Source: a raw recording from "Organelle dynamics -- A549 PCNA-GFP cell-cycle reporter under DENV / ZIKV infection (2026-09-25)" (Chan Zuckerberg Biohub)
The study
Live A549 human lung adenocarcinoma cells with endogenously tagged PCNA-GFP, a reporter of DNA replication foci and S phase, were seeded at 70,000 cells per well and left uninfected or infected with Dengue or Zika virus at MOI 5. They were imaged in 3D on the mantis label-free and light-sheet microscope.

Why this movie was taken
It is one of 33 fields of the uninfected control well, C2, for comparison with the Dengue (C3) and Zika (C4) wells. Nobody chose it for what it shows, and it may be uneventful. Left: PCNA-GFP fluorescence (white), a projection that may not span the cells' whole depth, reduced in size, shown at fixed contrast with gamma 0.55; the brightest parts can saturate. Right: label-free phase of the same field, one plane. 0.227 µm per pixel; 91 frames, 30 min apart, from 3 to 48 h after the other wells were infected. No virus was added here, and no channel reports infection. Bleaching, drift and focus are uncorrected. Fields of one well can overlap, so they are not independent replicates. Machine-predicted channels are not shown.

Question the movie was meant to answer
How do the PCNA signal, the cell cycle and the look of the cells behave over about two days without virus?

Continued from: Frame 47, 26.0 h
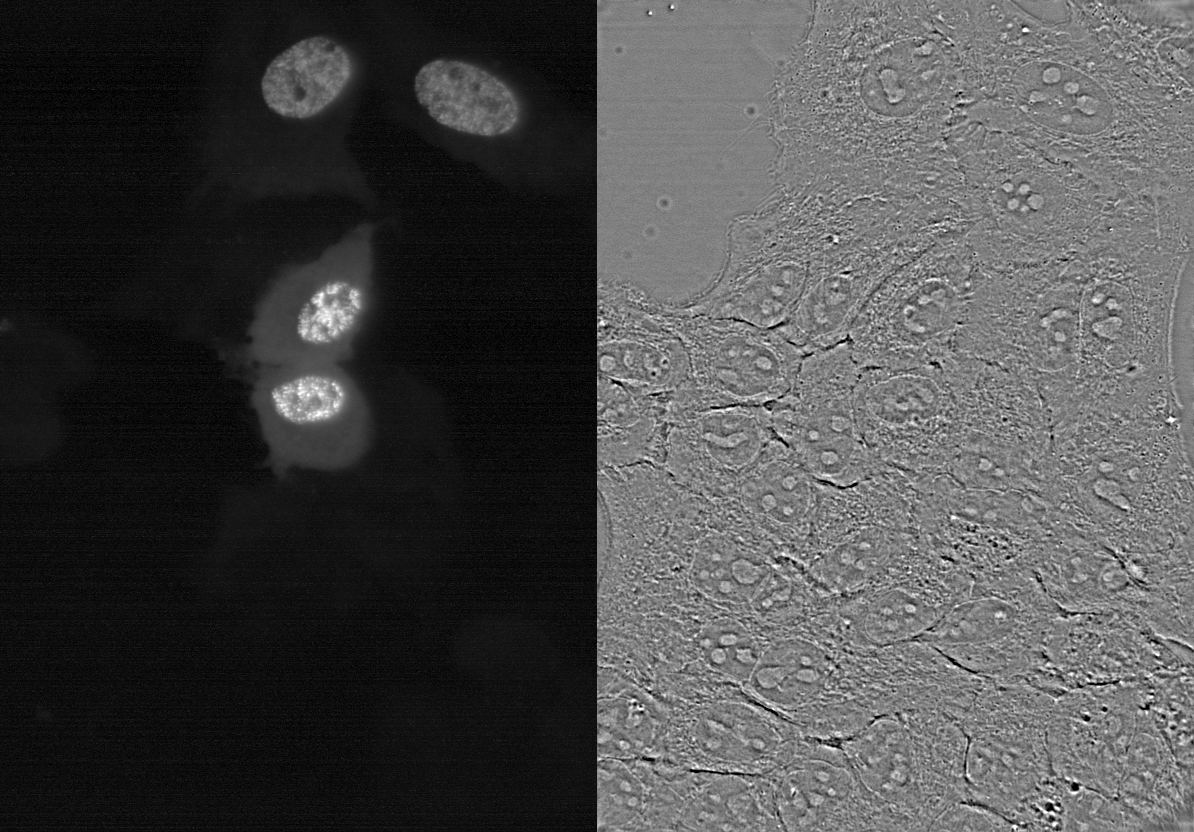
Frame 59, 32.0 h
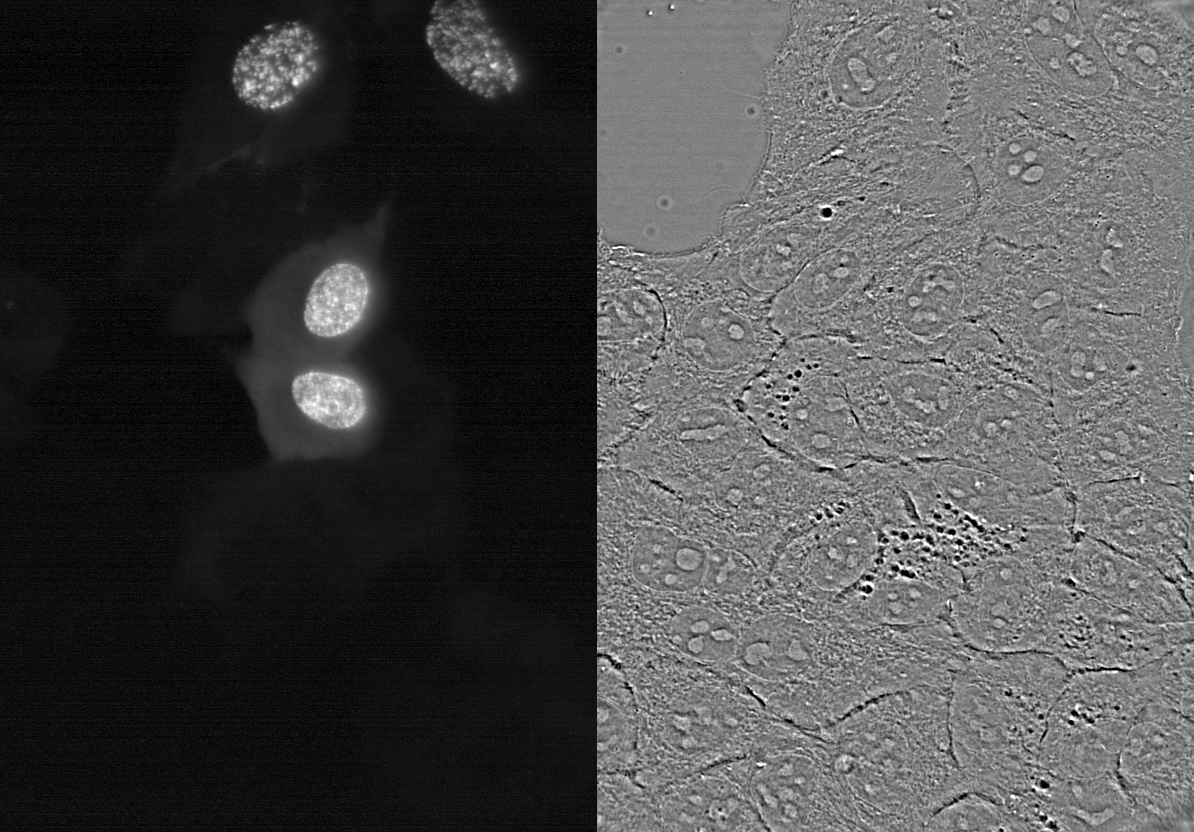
Both PCNA-positive sister pairs advance through S phase. In the older pair, fine mottling persists to about 28 h, brighter grains and a rim pattern emerge by 30-31 h, and coarse, separate foci on darker nucleoplasm fill both nuclei at 32 h. Coming 10-11 h after S entry, this order fits a move to later-replicating heterochromatin, so here coarse foci do mark mid-to-late S. The younger pair's bright entry clusters soften into finer, more even mottling by 28-29 h, as more domains probably replicate together. Their nuclei enlarge and PCNA begins to gather at the rim and around internal structures by 31-32 h, suggesting mid S.

PCNA-dark cells keep dividing. One at the side margin draws in at 28.5 h around a bar that is probably its chromosome plate, and two nuclei stand there by 29.5 h; the cell below it shows a similar plate at 30.5 h and has respread by 31 h.

Dark round bodies accumulate in several weakly labelled or dark cells, most densely from about 30 h beside a nucleus in the central island; a lower-island cell had carried similar ones since 3 h. Their contrast, opposite to dense nucleoli, suggests fluid-filled vacuoles, though focus could mislead and lipid droplets remain possible. They arise without virus, so similar bodies alone would not indicate infection. The free margin also advances, shrinking the open substrate.

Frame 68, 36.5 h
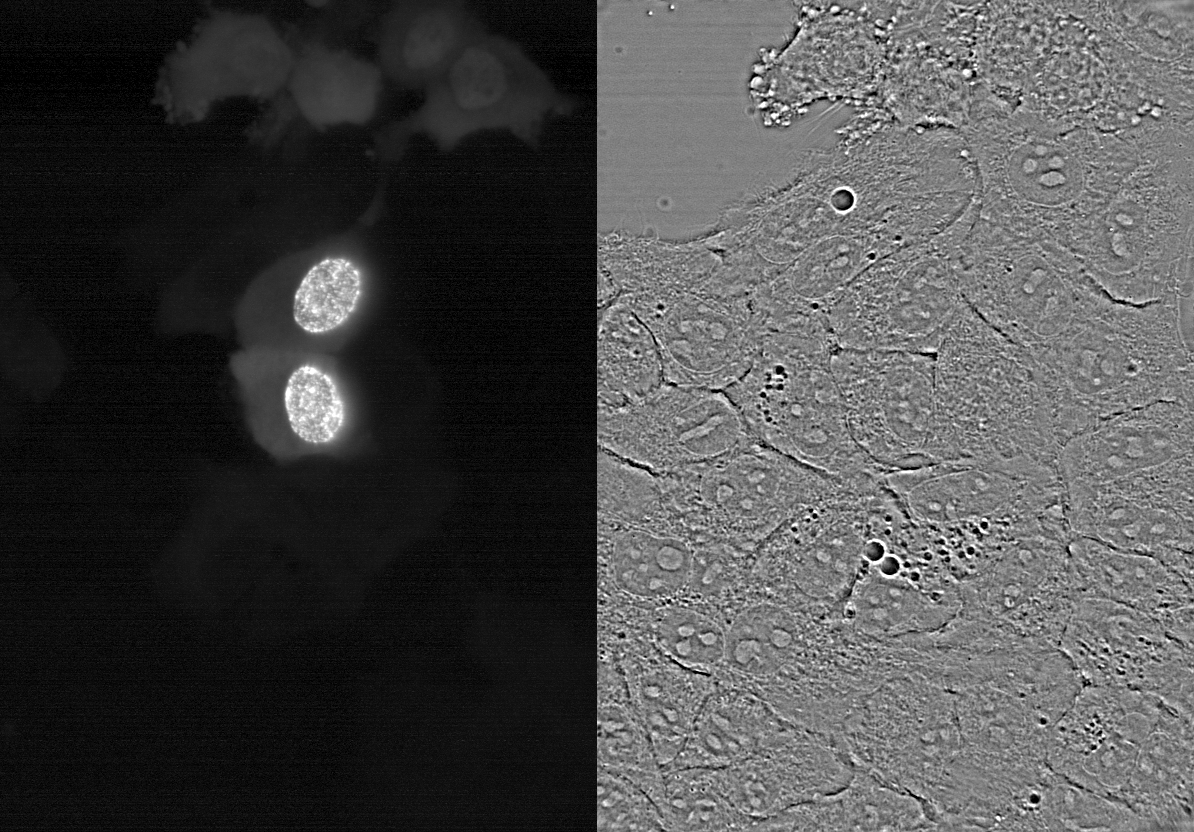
The older PCNA-positive sisters complete their cell cycle and divide half an hour apart. The left sister's late-S foci give way to diffuse nuclear PCNA around dark nucleoli by 33 h and the right's by 33.5 h, so the left finished S first despite entering it later (about 11 versus 12.5 h). By 35.5 h both cells have rounded with PCNA throughout, so their nuclear envelopes opened within the same half hour, after about 2-2.5 h of G2. They then part: by 36 h the right is already two bodies while the left stays round, and by 36.5 h the left has split as PCNA returns to nuclei in the right's blebbing daughters. The left's slightly longer mitosis thus explains its later division. Division to division took about 23.5-24 h.

The younger sisters reach mid-to-late S, with bright foci now studding the nuclear rim and interior about 11 h after entry.

A PCNA-dark cell in the lower island cleaves at 33 h; its daughters are flattening by 33.5 h, and nucleoli are distinct again by about 34-34.5 h. A few dark round bodies enlarge, probably by vacuole or droplet growth or fusion, though no merger was caught.

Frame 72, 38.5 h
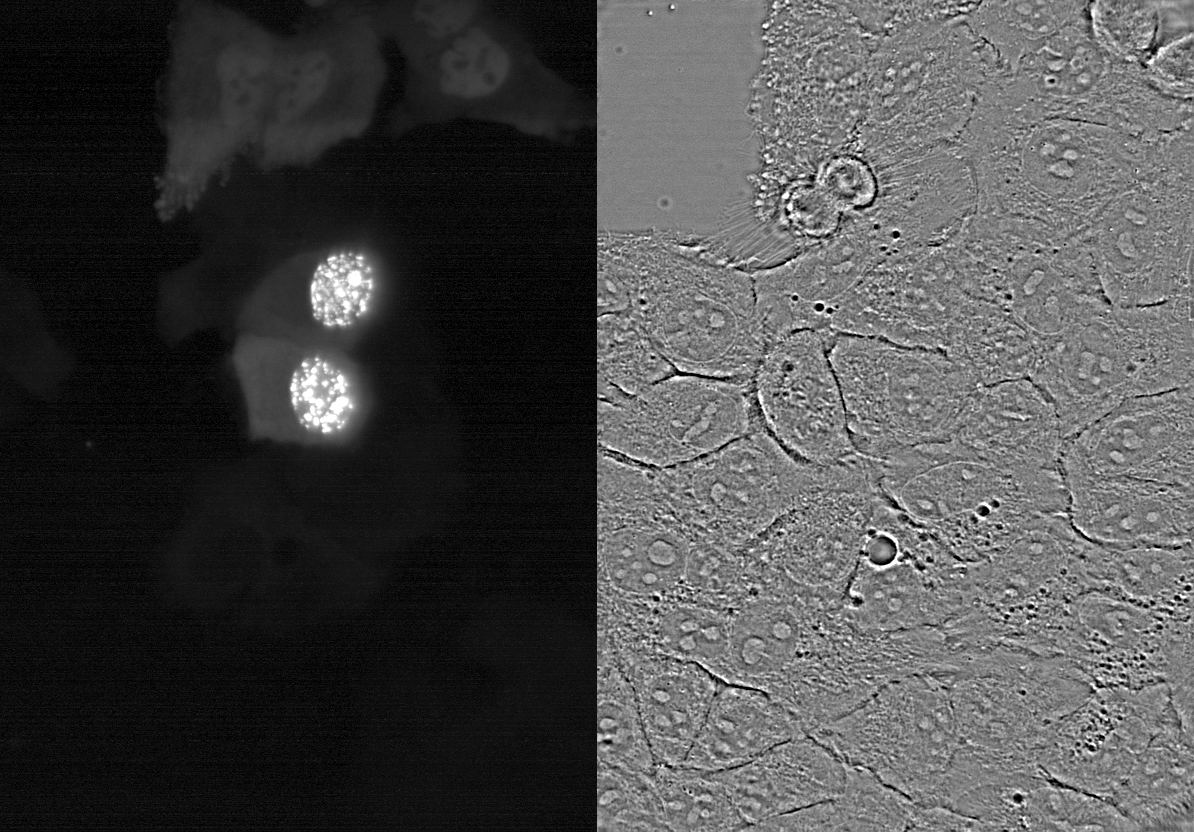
The younger PCNA-positive sisters move into late S phase. Their rim-studded foci resolve into fewer, larger clusters on darker nucleoplasm, consistent with forks now concentrated in late-replicating heterochromatin. The lower sister leads by 37.5-38 h despite entering S later. Still replicating 12.5-13.5 h after entry, the upper sister has outlasted the older pair's 11-12.5 h S phases and the lower has matched the longer of them.

The older sisters' daughters settle into G1: visible nuclei regain PCNA around dark nucleoli without foci as the cells spread, blebs persisting at the free-edge corner.

PCNA-dark cells divide quickly. A central one rounds at 37 h, is two blebbing bodies at 37.5 h and has flattened by 38 h. The free-edge cell rounds and cleaves between 38 and 38.5 h, and the large dark body it carried is no longer seen, so such a body does not bar a cell from mitosis. Another at the top splits after rounding at 38 h. A cell beside the sisters is drawing in, possibly for mitosis.

Two large dark bodies, about 4 and 5 µm across, become one slightly bigger body by 37.5 h, supporting fusion, while small ones nearby grow sparse, through fusion, loss or focus.

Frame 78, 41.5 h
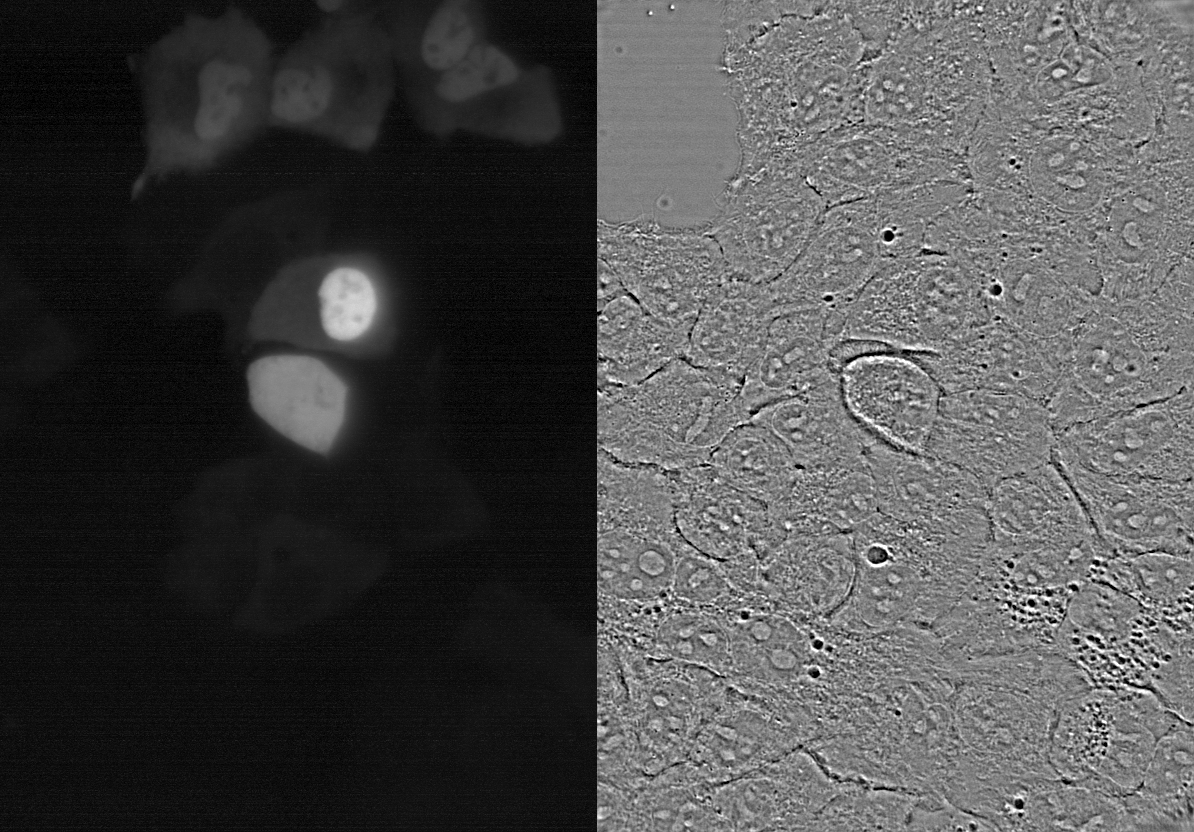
Both younger PCNA-positive sisters finish S phase, and the lower one enters mitosis. Its coarse foci collapse within 30 minutes into diffuse nuclear PCNA with a few tiny remnants at 39 h, as the last clamps unload; the upper sister thins to fewer foci at 39.5 h and is diffuse by 40 h. S phase therefore lasted about 13 and 15 h, so the first to enter finished last, as in the older pair. At 41.5 h PCNA fills the contracted lower cell evenly, so its nuclear envelope has opened after 2-2.5 h of G2, about 25 h after its birth. No furrow is visible. The upper sister stays in G2.

The older sisters' daughters remain in G1, their nuclei clearer, without foci, and the edge blebs gone by 41 h.

PCNA-dark cells cleave at 39, 39.5 and 40.5 h, including the one drawing in beside the sisters; others round and respread without a furrow being caught. The dense island thus still proliferates. Dark bodies have multiplied again in the lower island, possibly helped by focus.

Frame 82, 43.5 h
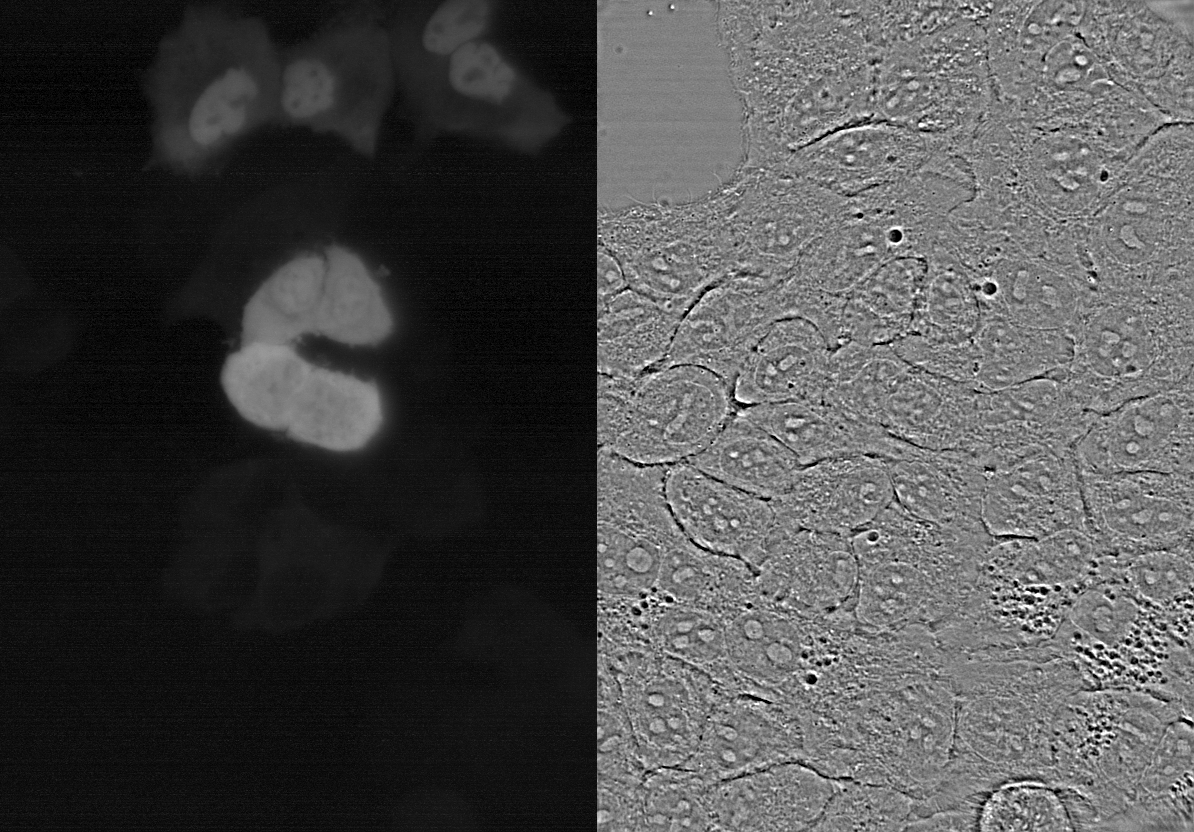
The younger PCNA-positive sisters both divide, closing a second full cycle in this lineage. By 42 h the lower sister is two blebbing daughters, with darker central streaks that probably mark condensed chromatin excluding PCNA. At that moment the upper sister's nuclear envelope is failing: its nuclear PCNA dims and blurs while the cytoplasm brightens, a redistribution only inferred in earlier divisions. By 42.5 h it is furrowing around two separated dark bands, consistent with anaphase or telophase, and by 43 h it is two cells. Its G2 lasted about 2 h, and birth to division took 25.5-26 h, longer than the older pair's 23.5-24 h.

All four daughters respread against one another. Their nuclei are faintly outlined but barely exceed the cytoplasm, so PCNA import is probably incomplete, although thick cytoplasm may mask it.

The older pair's daughters remain in G1, without foci, about 7 h after division. A PCNA-dark cell at the lower margin rounds by 43.5 h, probably entering mitosis.

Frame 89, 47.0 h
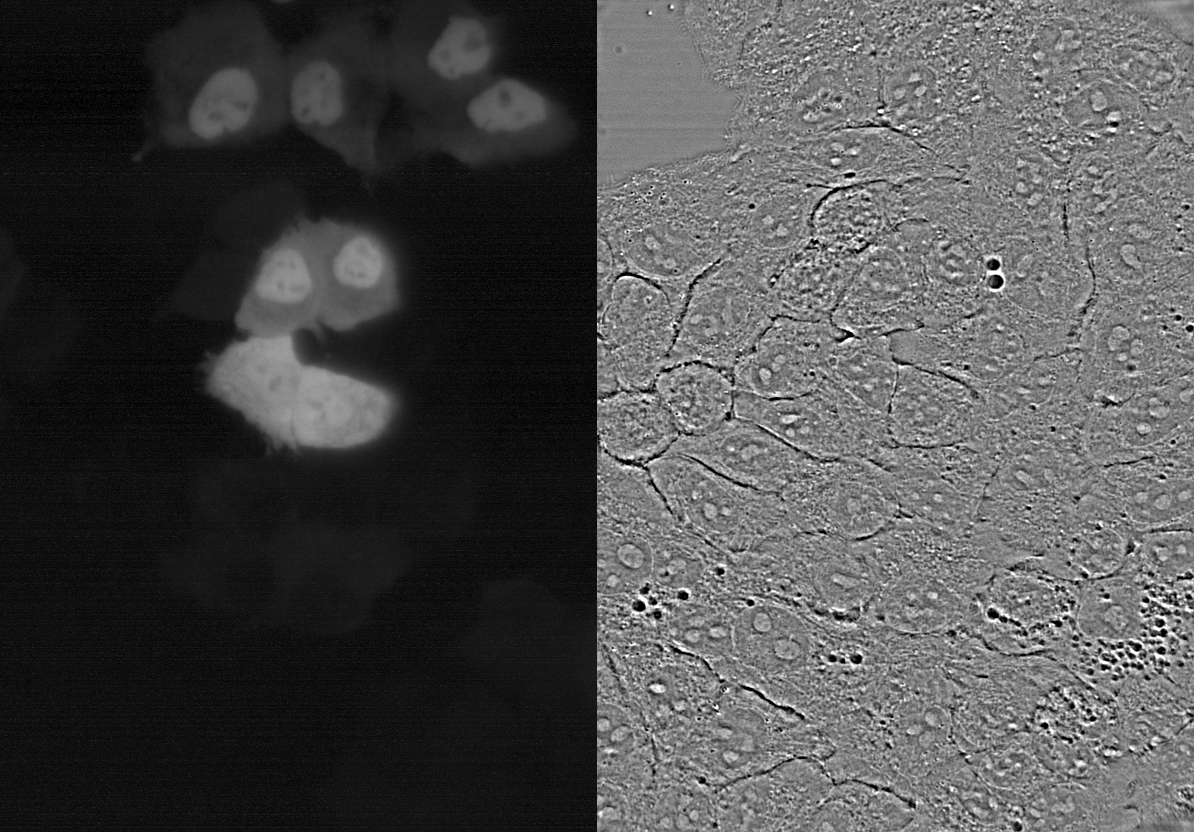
The two youngest pairs of PCNA-positive daughters, from the last two divisions, re-form nuclei at different rates. The upper pair's nuclei stand well above the cytoplasm around dark nucleoli by 46-47 h, about 3.5-4 h after division, which fits continued PCNA import in early G1. The lower pair divided first, yet its nuclei barely exceed the bright cytoplasm at 47 h. These cells stay compact, so overlying cytoplasm in the projection probably masks nuclear PCNA, although slower import is possible.

The older pair's four daughters still show diffuse nuclear PCNA without foci about 10.5-11 h after division. Their mothers began S after 8-9 h, so this G1 is longer; crowding may contribute, but this is only a guess.

Division continues nonetheless. The weakly labelled cell beside the upper pair draws in at 46 h and is two blebbing bodies at 46.5 h, and a PCNA-dark cell at the island's side rounds and splits over the same interval. The island advances further over the remaining open substrate.

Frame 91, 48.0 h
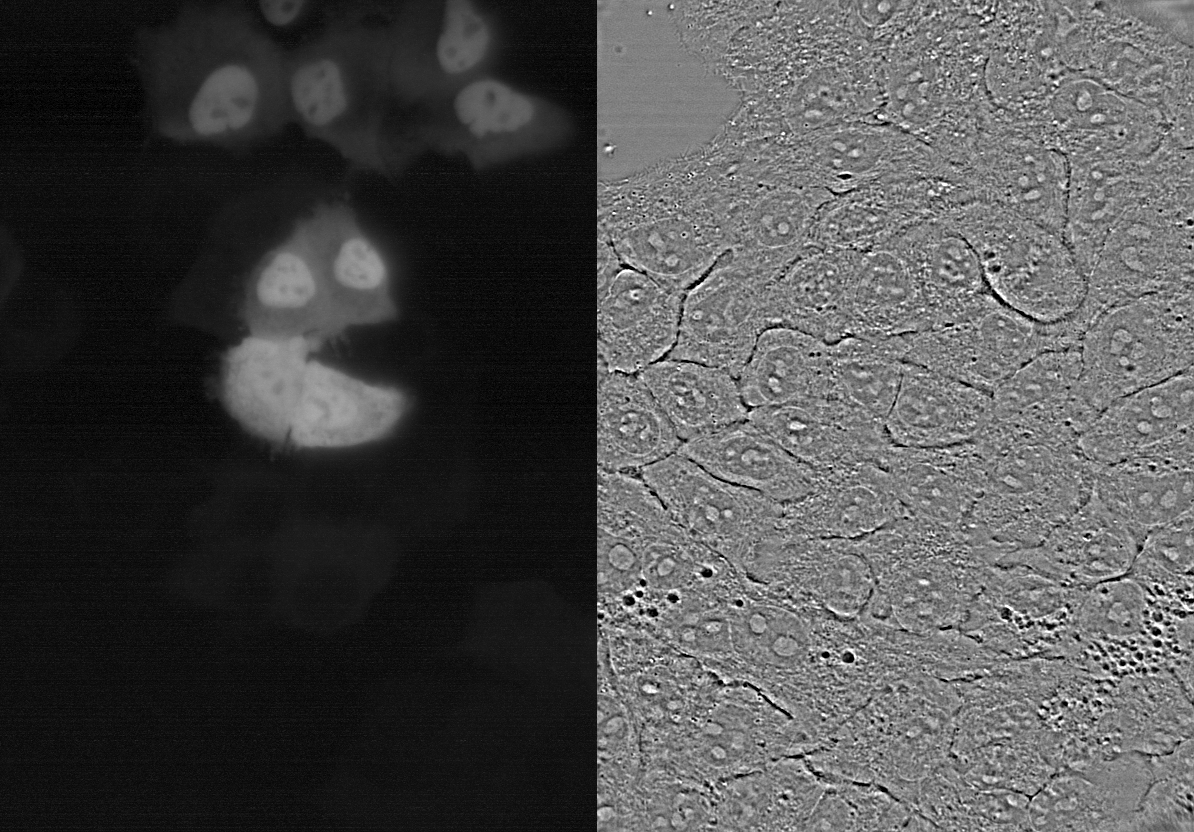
The four daughters of the older PCNA-positive pair are still in G1 when recording ends, 11.5-12 h after birth, their PCNA diffuse around nucleoli and free of foci. They have outlasted their mothers' 8-9 h G1, but S entry is unobserved, so the cause remains open. The upper young pair also looks like settled G1, still extending into the island. The lower pair stays compact, its nuclei barely exceeding bright cytoplasm.

Recently divided dark or weakly labelled cells reach interphase quickly: the two blebbing bodies beside the upper pair flatten, and the rounded pair at the island's side spreads with nucleoli distinct again by 48 h, about 1.5 h after splitting.

Beside the upper pair, a dark cell acquires a sharply curved border within 30 minutes as two large dark bodies nearly vanish there. It may be rounding for mitosis, with vacuoles collapsing or leaving focus; no division is seen. Without virus, then, these cells proliferate throughout, yet still form such bodies.

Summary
PCNA loads onto DNA at replication forks, unloads as they terminate, and spreads through the cell when the nuclear envelope opens, so its distribution reports cell-cycle stage. Two strongly labelled founders, in S phase at 3 h, pass from replication foci to diffuse G2 PCNA and divide by 12.5 and 16.5 h. Their daughters re-form nuclei that regain PCNA, spend about 8-9.5 h in G1, then enter S at 21-22 h (older pair) and 25-26 h (younger pair). Foci progress from bright entry clusters through fine mottling to coarse late clusters over 11-15 h. A G2 of about 2-2.5 h follows, and the pairs divide at 36-36.5 and 42-42.5 h, giving cycles of about 23.5-26 h and eight labelled descendants. No new S entry is seen by 48 h. PCNA-dark cells also divide repeatedly, from the first one caught at 6.5 h onward, rounding and respreading within about 1-2 h. The island becomes a crowded sheet, and open substrate shrinks from about 36% of the field to 3%.

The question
The movie answers partly. Without virus, labelled cells complete an orderly cycle: S-phase foci (3 and 26 h), diffuse G2 PCNA (15.5 h; upper cell at 41.5 h), whole-cell PCNA in mitosis (lower cell at 41.5 h) and nuclear recovery in G1 (15.5 and 48 h). Summed fluorescence falls as cells round and largely recovers as they respread, so that dip should not be read as PCNA destruction. Their look stays healthy: cells spread, divide, tighten contacts and keep clear nucleoli, with no death established. Some nevertheless carry dark bodies, one cell from 3 h and more by 41.5 and 48 h. The timings come from only two founder lineages in one field, and most cells are too dim to stage by PCNA. Differences in brightness mix tag expression, cell thickness and bleaching, and without infected fields no viral effect can be judged.

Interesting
1. In both sister pairs, the cell entering S later finished first (S about 11 versus 12.5 h, and 13 versus 15 h). A longer G1 may prepare cells for faster replication. Low confidence: two pairs, 30-min sampling. Track many sisters every 5-10 min, with EdU pulses to check S boundaries.

2. The older pair's four daughters remain without foci 11.5-12 h after birth, although their mothers began S after 8-9 h. Their nuclear PCNA is not falling and, where measured, has reached about 70-90% of the mothers' level just before S. In non-transformed cells PCNA drops on contact inhibition, but in HeLa it does not [PMC5464964], so this only weakly favours slow G1 over quiescence. Crowding, depleted medium, light exposure or inherited replication stress could cause the delay. Vary density, medium and light dose, with CDK2-activity, p21 and p27 readouts.

3. Dark round bodies accumulate in some uninfected cells. Two of about 4 and 5 µm apparently became one by 37.5 h, and a large one disappeared as its cell divided by 38.5 h. They may be vacuoles or lipid droplets reflecting endolysosomal or metabolic change. Their presence is fairly certain, their identity and fusion less so. Test with lipid and lysosome dyes, endocytic tracers and faster 3D imaging.

